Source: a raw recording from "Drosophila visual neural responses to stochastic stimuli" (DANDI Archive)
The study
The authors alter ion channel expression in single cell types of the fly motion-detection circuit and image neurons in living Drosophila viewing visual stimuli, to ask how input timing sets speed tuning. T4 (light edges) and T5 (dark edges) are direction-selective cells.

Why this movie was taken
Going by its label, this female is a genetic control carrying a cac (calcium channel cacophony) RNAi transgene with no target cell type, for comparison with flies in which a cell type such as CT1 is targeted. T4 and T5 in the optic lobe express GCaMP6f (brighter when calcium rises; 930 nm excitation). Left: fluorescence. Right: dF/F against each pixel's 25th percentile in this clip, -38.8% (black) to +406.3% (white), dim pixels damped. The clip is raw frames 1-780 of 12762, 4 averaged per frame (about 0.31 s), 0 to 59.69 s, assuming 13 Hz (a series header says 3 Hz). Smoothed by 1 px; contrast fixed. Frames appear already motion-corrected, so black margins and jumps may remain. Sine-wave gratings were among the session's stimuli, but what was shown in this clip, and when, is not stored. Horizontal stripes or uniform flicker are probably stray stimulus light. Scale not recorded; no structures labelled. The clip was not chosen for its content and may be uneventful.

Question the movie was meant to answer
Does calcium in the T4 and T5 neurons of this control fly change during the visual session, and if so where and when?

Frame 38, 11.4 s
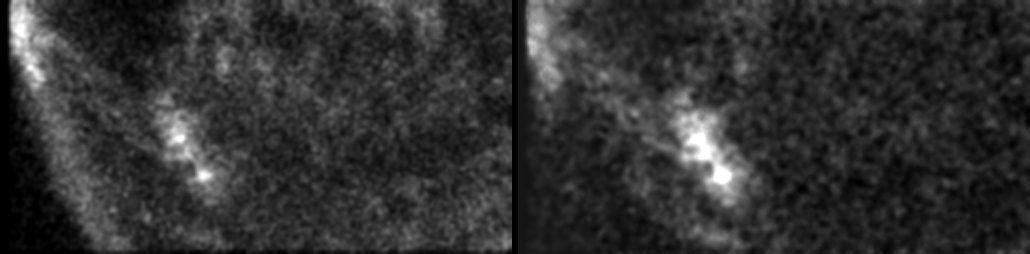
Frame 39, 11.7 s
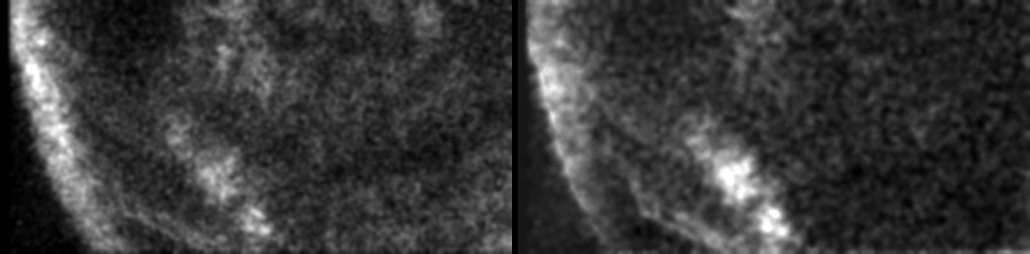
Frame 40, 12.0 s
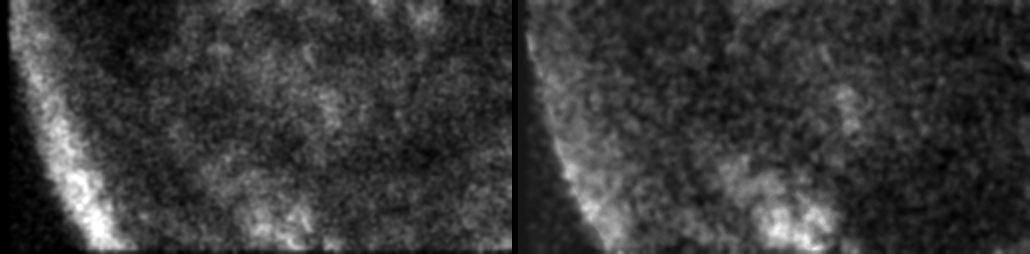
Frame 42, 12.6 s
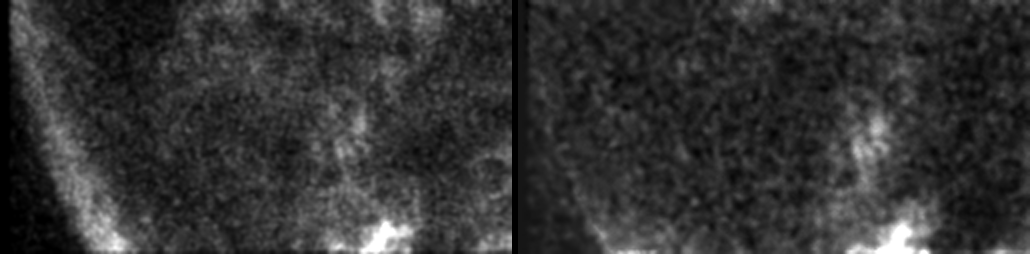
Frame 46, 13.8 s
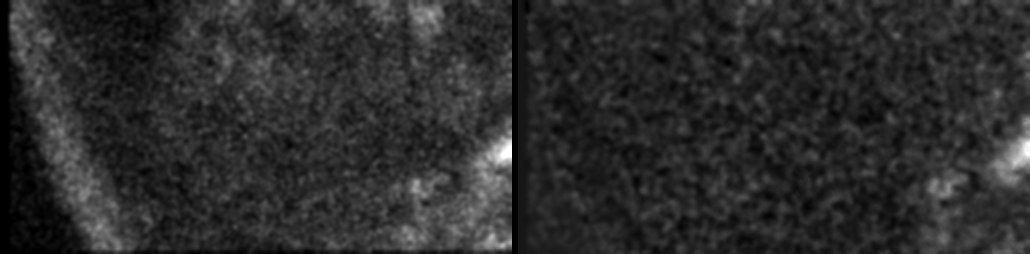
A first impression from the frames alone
Travel direction and margin-band recruitment vary separately, giving all four combinations and a prediction for what follows the clip. Seen: sweep 1 runs down the track with the band strongly active, and sweep 2 runs down with the band nearly flat. Sweep 3 runs up with the band strongly active, and sweep 4 runs up with the band flat. Band activity alternates while direction changes only after a pair. Known: T4 cells prefer light edges and T5 cells dark edges; T4 dendrites lie in medulla layer M10 and T5 dendrites in the lobula. Inference: this is the pattern expected from light then dark edges in one direction, then light then dark edges in the opposite direction. The band would be T4 dendrites, and the band-free sweeps T5 output. The fifth response (56.9 s on) starts at the far edge along a less clear axis and includes a weak band rise. It could be a light edge on another axis, so the next response about 11-12 s later should repeat its route without the band. The notes describe alternation and reversal separately, but not this forward prediction. Four events do not prove it, and the stimulus is not stored.

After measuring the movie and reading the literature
Outer band joins only screen-brightening waves
In one fly's motion-detecting neurons, waves of activity crossed one way twice and then back twice, and an outer band joined strongly only when the screen was getting brighter, which fits light-edge cells having their dendrites there; one other fly repeated this cleanly and a second only in part.

Three tests the full interpretation needs could not be run: a stimulus log, flies with only T4 or only T5 labelled, and frames after 59.7 s. Cell identity and the first reader's forecast are therefore untested.

The observation itself holds in this fly. A margin band rose by 1.26, 0.11, 1.52 and 0.04 over four sweeps, against a quiet maximum of 0.10, and by 0.50 in a fifth event. The inner track reached 0.72-0.97 in all four sweeps. Sweeps 1 and 2 ran one way and 3 and 4 the other: timing maps agreed within pairs (+0.89, +0.92) and opposed across them (-0.74 to -0.88). A first map over the whole field gave only +0.09 for sweeps 1 and 2, so the result depends on measuring the track neuropil.

The best evidence lies outside the brain. Off-tissue light rose with events 1, 3 and 5 and fell with 2 and 4, and in four other scorable flies all 20 events had the same sign, 18 above 2 SD. If this is screen glow, the band prefers brightening. The glow is too small and too slow to make the band signal.

The band repeat is limited. Over three flies with a visible band, 8 of 9 brightenings gave an above-noise rise. Of 6 darkenings, 3 were within noise, 1 was marginal and 2 were clearly above, both in 15983351. The clean repeat is a CT1-knockdown fly, not a control. The direction order was complete in 3 of 4 other flies. Band activity also appeared on a steady screen: near 28-31 s in the dark, and at 38-46 s in light in one fly.

T4 cells detect light edges with dendrites in medulla layer 10; T5 cells detect dark edges with dendrites in the lobula (established). The band is most simply T4 dendrites, and the sweeps light and dark edges. Fibres between band and inner neuropil, the expected route of T4 axons, follow the band in all five main-fly events: 0.68, 0.10, 1.14, -0.01, 0.43. That is consistent, not proof. The fifth event fits a light edge on another axis, but its inner response barely travels.

Averaging four raw frames blurs timing but cannot create this alternation; median drift was at most 0.3 px. The short excerpt gives only two full cycles.

The nearest opened paper, a review, already reports T4/T5 edge selectivity, and another laboratory always starts T4/T5 recordings with such edges. The source paper was unreadable. This is a correct, ordinary result; what remains is a way to read unstored stimulus polarity.

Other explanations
1. Stray light makes the band signal. For: band peaks occur while off-tissue light rises. Against: it adds only about 15-40 raw units and stays raised for about 8-10 s, while the band gains about 350-420, travels and decays within about 2 s; band rises survive subtraction. About 2%.
2. Motion or focus drift. For: single-frame shifts up to 1.8 px in the main fly's sweep 1, and up to 8.6 px in 15983322's sweep 3. Against: main median shift at most 0.3 px; the signal travels along fixed anatomy in opposite directions. Focus changes cannot be measured in one plane. About 2%.
3. Gating by state, adaptation or trial order rather than polarity. For: only two strong/weak cycles per fly, fixed order in all flies, so polarity and order are not separable by shuffling; 15983351 breaks the pattern. Against: brightness reverses with each event and the track still responds. About 5%.
4. A broad bar or very slow grating rather than edges. For: sine gratings were used in the session. Against: brightness ramps once and holds for about 8-10 s. A bar wide enough to fill the screen is nearly equivalent. About 8%.
5. The band is not T4 dendrites (for example another labelled compartment). For: no anatomical label or single-type fly. Against: it is a layer joined to the inner neuropil by fibres that respond with it, with retinotopic travel and brightening preference. About 12%.
6. Whole-screen brightening without motion. Against: the band is activated in sequence over 5-6 frames, reversed between sweeps 1 and 3. Under 3%.

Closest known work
Nearest: PMC7069908 (opened, passages; review summarising Maisak et al. 2013, which I did not open). Same: T4 respond to moving light edges with little response to dark edges, T5 the reverse; T4 arise in medulla layer 10, T5 in the posterior lobula layer. Differs: polarity shown with T4-only and T5-only lines, not as a band against a mixed track in one plane.
PMC13211874 (opened, passages). Same: T4/T5 recordings always start with light and dark edges in four directions, used to sort pixels by contrast preference. Differs: another laboratory and rig, 20 deg/s, pseudorandom order; analysis passages read concern axon terminals in the lobula plate.
PMC5582866 (opened, passages). Same: T4 dendrites in proximal medulla, T5 dendrites in lobula, four directions. Differs: apparent-motion mechanism study.
PMC6797552 (opened, passages). Same: T4 connect medulla to lobula plate, consistent with the responding fibres. Differs: electron microscopy only.
PMC5047565 (search abstract only). Same: two-photon calcium imaging of T4/T5 terminals. Differs: diagonal motion.
Left as new: only a reading of the unstored stimulus polarity from off-tissue light in these files; no new biology.

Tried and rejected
Whole-field peak-time correlation was mixed in all five movies (for example 1 vs 2: main +0.09, 15983322 -0.10, 15983351 -0.67) because it includes far-right regions with different or sustained activity. I then restricted the region and windows after seeing that result, so the choice was not blind. The per-sweep centroid path jumps between several active patches and was not used for direction. The narrow strip beside the band was too weak for sweep 4. 15982456 was not scored. The darkest-4% region in 15982185 includes bright tissue events near 46-48 s, so a new darkest region was used; for 15983351 the region is a dark gap inside the field, so tissue can leak in. Not runnable: forecast beyond the clip, stimulus log, T4-only or T5-only flies, repeats of one stimulus.

Processing: each frame averages 4 raw frames (0.31 s), which blurs travel and sets the 5-6 frame sweep estimate, but cannot create opposite orders or alternate band recruitment. The dF/F panel was not used for numbers; measurements come from the 8-bit fluorescence panel with gamma reversed. The 60 s excerpt limits the pattern to two cycles and one partial cycle. Clipping slightly lowers strong band peaks.

